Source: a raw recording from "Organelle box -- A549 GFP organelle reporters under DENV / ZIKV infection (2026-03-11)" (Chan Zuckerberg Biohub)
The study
Live A549 human lung adenocarcinoma cells, each well carrying one GFP-tagged organelle marker, were imaged in 3D every 6 hours on a spinning-disk confocal. There were two uninfected wells, one Dengue-virus well and one Zika-virus well per marker.

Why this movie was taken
It is one field of uninfected well A4, a control for the infected wells, in a collection made to follow organelles over time with and without virus. Left panel: GFP-tagged RPL36, a marker for ribosomes, as the archive's maximum projection, which may not span the whole cell depth; gamma 0.7, and the brightest parts can saturate. Right panel: label-free phase of the same field, one plane, reconstructed from brightfield. Scale 0.353 µm per pixel. There are only 4 frames, at 0, 6, 12 and 18 h after the first frame; in infected wells filming began a few hours after virus was added. Cells can move, divide or detach unseen between frames. Contrast is fixed; bleaching, drift and focus were not corrected. The field was not chosen for what it shows and may be uneventful; fields of one well may overlap.

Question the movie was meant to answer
Without virus, do the distribution and brightness of the RPL36 signal, and the shape, number and position of the cells, change or stay the same over 18 h?

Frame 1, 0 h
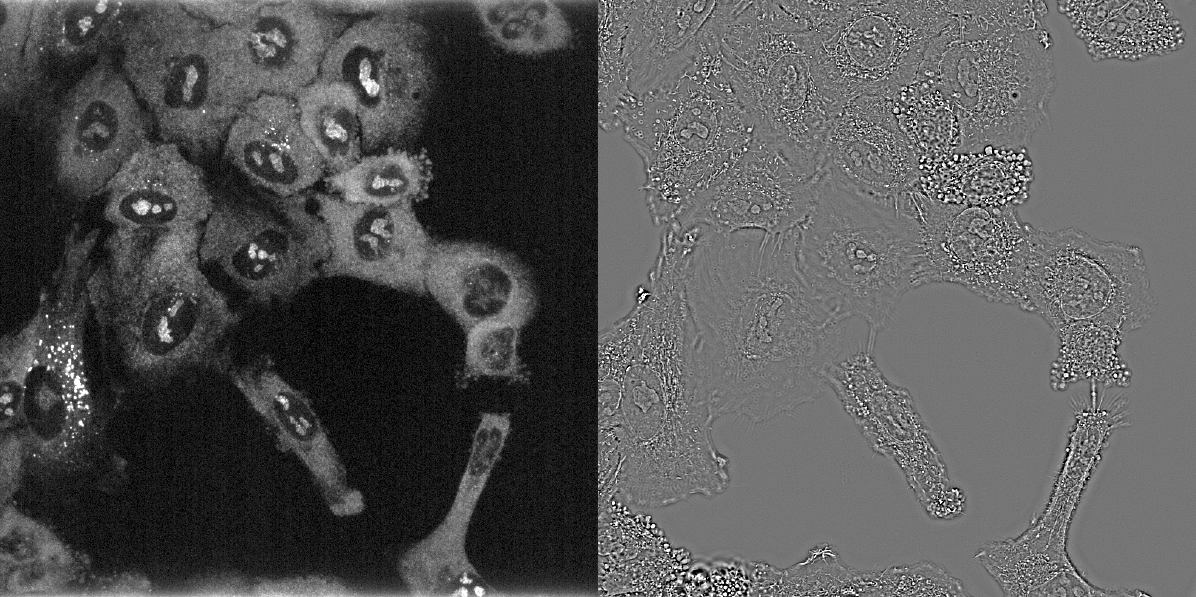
These A549 cells are making ribosomes, and tagged RPL36, a protein of the large (60S) subunit, marks both ends of that pathway. From other work, RPL36 is made in the cytoplasm, imported into the nucleus and assembled onto pre-rRNA in nucleoli; the new subunits then cross the nucleoplasm and leave through nuclear pores to join the translating pool. The steady state is visible here: most nuclei hold one to several bright, lobed nucleoli in dark nucleoplasm, surrounded by diffuse cytoplasmic signal. The dark nucleoplasm suggests that little tagged protein lingers in transit, though a snapshot cannot measure flux.

Cells differ. Two cells at the end of the chain along the island's free edge, and the elongated cell facing them, have only faint patches and fine foci of RPL36 in the nucleus. Their cytoplasm is about as bright as elsewhere, so low expression alone is unlikely. Nucleoli come apart as cells enter mitosis and re-form from small bodies as it ends (PMC3347620), which could give this look, but so could poor depth sampling of tall cells. A few cells carry bright cytoplasmic puncta, densest in one at the left margin; these may be lysosomes, RPL36 aggregates or autofluorescence.

The cells form a loose epithelial sheet beside open substrate. Inner cells are broad and flat, while two elongated cells reach into the gap, each joined to a neighbour by thin strands that could be retraction fibres. Several compact edge cells have knobbly, bleb-like surfaces. No cell is clearly in mitosis.

With no virus, later frames will show how much ribosome distribution and cell arrangement vary on their own.

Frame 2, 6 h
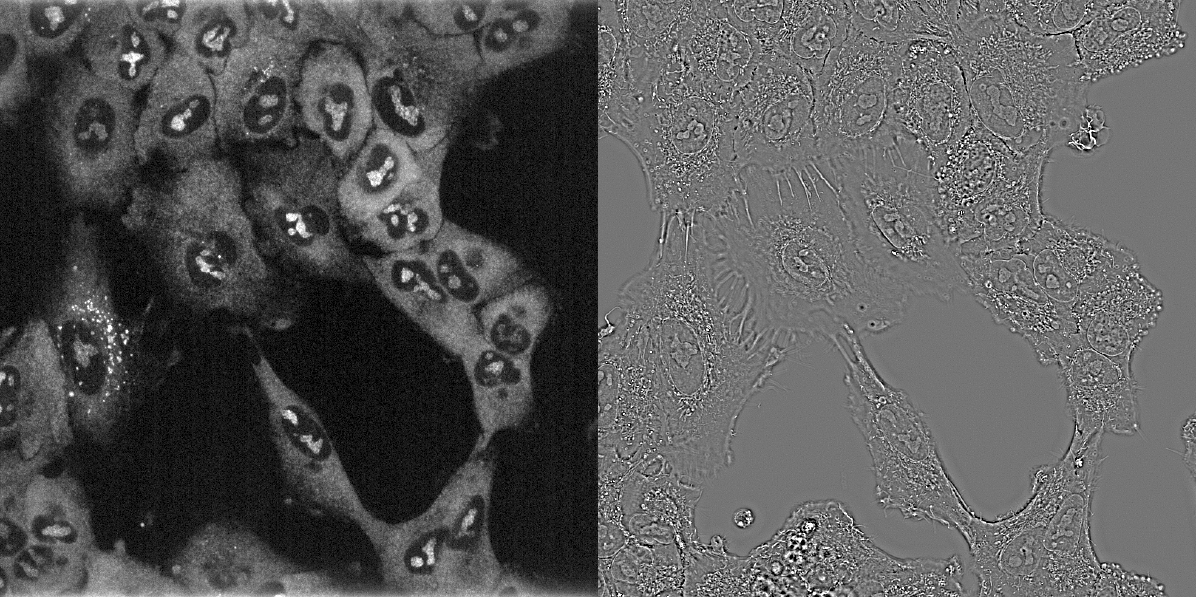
The sheet keeps its ribosome pattern while rearranging and probably growing. RPL36 still fills nucleoli and cytoplasm, with dark nucleoplasm between, so its steady state seems to outlast cell movement. The edge chain now holds six nuclei where four lay, two sets as close pairs; division is the likely source, unseen between frames, though crowding could contribute. All six now have distinct nucleoli, mostly bright. The earlier cells with only faint foci may therefore have been nearing or leaving mitosis, when nucleoli disassemble and rebuild; depth sampling remains possible.

The most knobbly cell of the chain is gone, although beaded margins persist on other edge cells. A smooth, bright-cytoplasm cell nearby suggests it respread, but a small refractile body off the edge could be a dying cell's remnant.

The gap-spanning cell has lost its knobbly tip and now touches the lower cells, which also join the edge chain. The open space is thus split into two enclosed gaps, about 2,400 µm² on the punctate cell's side and 2,900 µm² on the chain's side. Flat inner cells trail long, probable retraction fibres, consistent with crawling. Puncta persist in a left-hand cell, now somewhat fewer, dimmer overall and nearer its nucleus.

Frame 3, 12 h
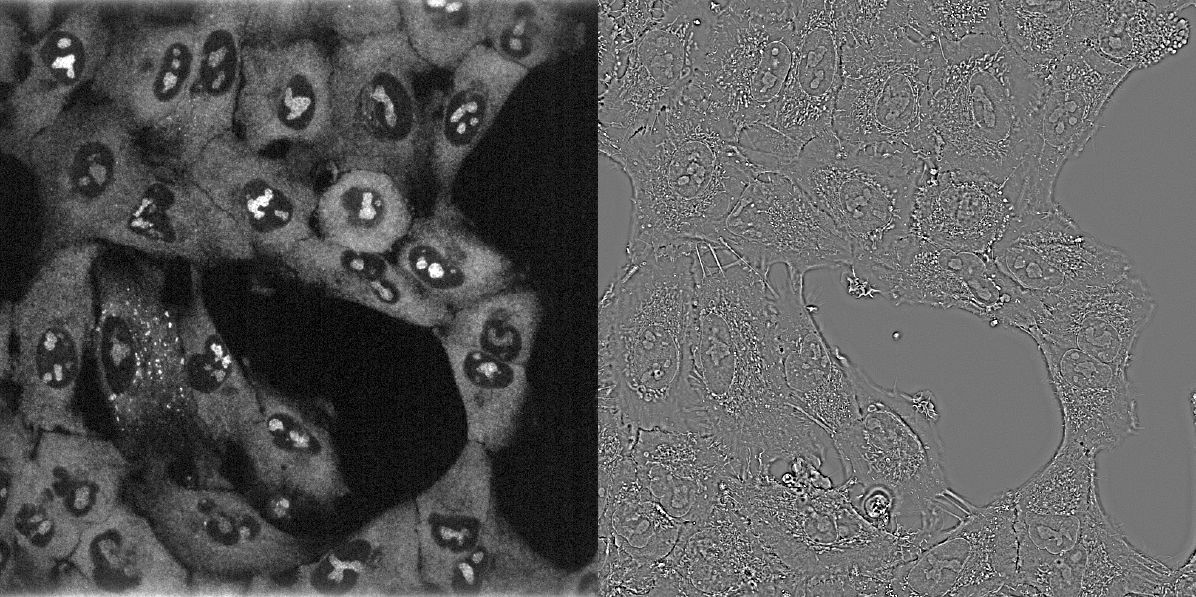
The cells have filled one of the two enclosed gaps, probably by crawling and spreading. The space between the punctate cell and the gap-spanning cell now holds flattened cells, including one whose arrival was not caught. The spanning cell, recognisable by its paired nucleoli, has shortened and broadened; thin strands at its lower end suggest its bridge to the lower cells pulled free, leaving retraction fibres. If so, adhesion here is reversible. The other gap, between the spanning cell and the edge chain, has not shrunk, staying near 2,900 µm² with a smooth, taut cell edge. Closure is therefore local rather than an even advance of the whole sheet.

Ribosome distribution holds: nucleoli stay bright against dark nucleoplasm. One compact, rounded cell has greyer nucleoplasm, from cytoplasm projected over it or possibly early mitosis, though its solid bright nucleoli argue against the latter. The puncta are now more scattered, so they move with their cell rather than being fixed debris, and they continue to dim.

The lower edge-chain pair, if the same cells, still has one dim nucleolus set; nucleoli typically rebuild within hours of mitosis, which weakens recent division as the explanation for that cell's dimness. Refractile bodies around the gaps suggest occasional death or shed debris.

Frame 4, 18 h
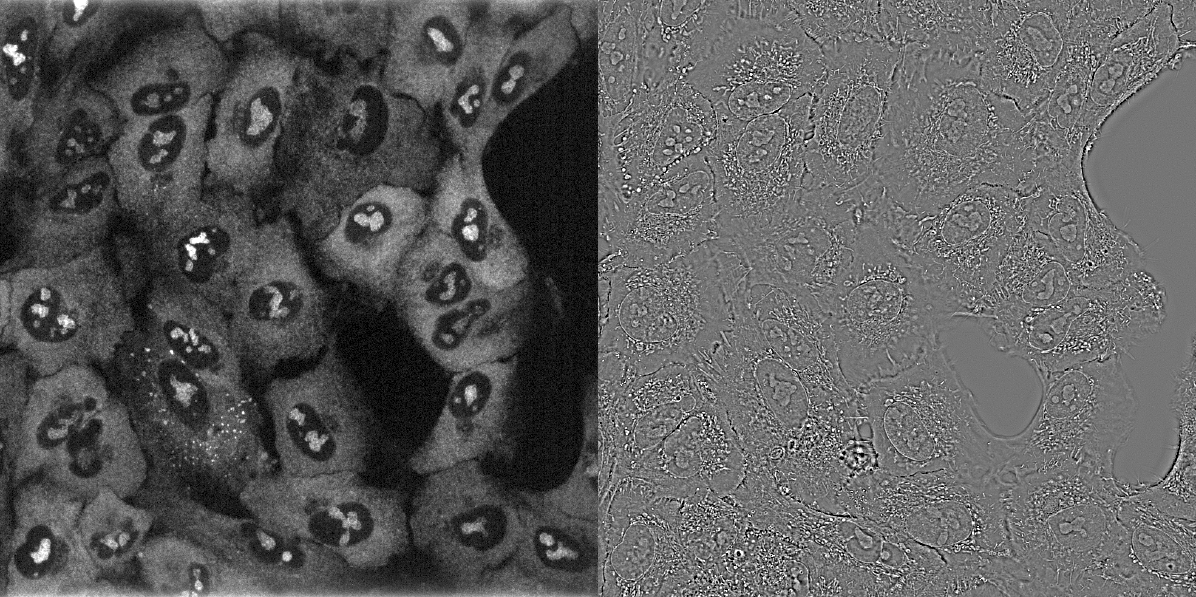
The sheet has closed most of the remaining enclosed gap, which falls from about 2,900 to 600 µm² in phase, probably by crawling and spreading from several sides, perhaps with some growth. Broad cells occupy its former left half, and the punctate cell has moved toward it, its nucleus some 25 µm from where it was. Its puncta still lie mostly on the gap-facing side of the nucleus, as in every earlier frame, but are now much dimmer while its nucleolus is not, so their loss is unlikely to be simple bleaching of the whole signal. Phase shows thin cell margins extending beyond the obvious RPL36 signal, so dark clefts there need not be bare substrate; such lamellae are thin and typically ribosome-poor. The remaining gap keeps a smooth, concave edge, perhaps under actomyosin tension; in other epithelia concave edges favour purse-string closure over crawling (PMC12527913).

The compact, rounded cell has apparently respread, still with one nucleus but now darker nucleoplasm. This favours projected cytoplasm over early mitosis as the cause of its earlier greyness. A broad upper cell looks dimmer in both cytoplasm and nucleoli, perhaps because it flattened, though less RPL36 or a change in depth sampling would look the same.

RPL36 stays in nucleoli and cytoplasm throughout. Thus, without virus, ribosome distribution is stable over 18 h while cell brightness, shape and position vary; six-hour gaps leave divisions and some identities unresolved.

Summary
RPL36 follows large ribosomal subunits: from other work, it enters the nucleus, joins pre-rRNA in nucleoli and leaves in new subunits for the cytoplasm. At all four times, RPL36 fills lobed nucleoli and cytoplasm, with darker nucleoplasm between, consistent with sustained ribosome production, though the frames cannot measure its rate. The exceptions are three edge nuclei at 0 h that show only faint foci.

Around this stable pattern, the epithelial sheet reorganised. Cells covered about 67% of the field in phase at 0 h, then 75%, 82% and 93%. At 0 h, elongated cells reached into open substrate. By 6 h they had joined neighbours and enclosed two gaps, while the edge chain held more nuclei, some in close pairs that suggest division. By 12 h, flattened cells had filled the gap beside the punctate cell, and the spanning cell had shortened, leaving probable retraction fibres; the other gap had not shrunk. By 18 h that gap too was mostly closed, from about 2,900 to 600 µm², probably by crawling and spreading, with growth possibly helping. The remaining edge stayed smooth and concave, suggesting tension. Individual cells rounded and respread, and refractile bodies suggest occasional death or shed debris.

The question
The movie answers this partly. Ribosome distribution stays the same at compartment level: all four frames show RPL36 in nucleoli and cytoplasm. Typical cytoplasmic brightness falls only about 10% over 18 h, and three other uninfected fields fall by roughly 10 to 20%; spreading, depth sampling, expression and uncorrected bleaching or focus could each contribute. Single cells vary more: one broad upper cell, if the same throughout, dims clearly in both cytoplasm and nucleoli. Cell shape and position clearly change in every interval. Visible nuclei rise from roughly 20 to 30, mostly in the first 6 h, but division and entry into the field cannot be separated. One field, four frames and no visible mitosis cannot define normal variation for the whole well.

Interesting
1. One left-hand cell, probably the same throughout, carries many RPL36-channel puncta whose summed signal falls by about 70% over 18 h, although their number changes little and the cell's nucleolus does not dim. They could be lysosomes receiving ribosomes, a known turnover route (PMC6952998), protein aggregates or autofluorescence; breakdown, dispersal, selective bleaching or a change in depth sampling could explain the fading. Their presence and fading are well supported; their identity is not. Lysosome staining, an untagged control and blocking autophagy would help distinguish these.

2. A lower-left cell at 18 h has a strongly lobed nucleus or several overlapping nuclei, and similar clusters appear nearby at 6 and 12 h. This could reflect failed cytokinesis, mitotic slippage or overlapping cells. I am moderately sure of the form, but not that it is one lineage. DNA and membrane labels with imaging every few minutes would test it.

3. Three edge nuclei at 0 h lack solid RPL36 nucleoli although their cytoplasm is bright, and by 6 h the chain there holds close pairs of nuclei with distinct nucleoli. Passage through mitosis is possible, as is poor depth sampling. Separately, one nucleus of the lower chain pair keeps dim nucleoli from 6 to 12 h, if these are the same cells, beside a partner with brighter ones. Lower ribosome production is possible there, as are lower expression and depth sampling. Confidence is low. Frequent full-depth stacks with DNA, pre-rRNA labelling and a second nucleolar marker would separate these.

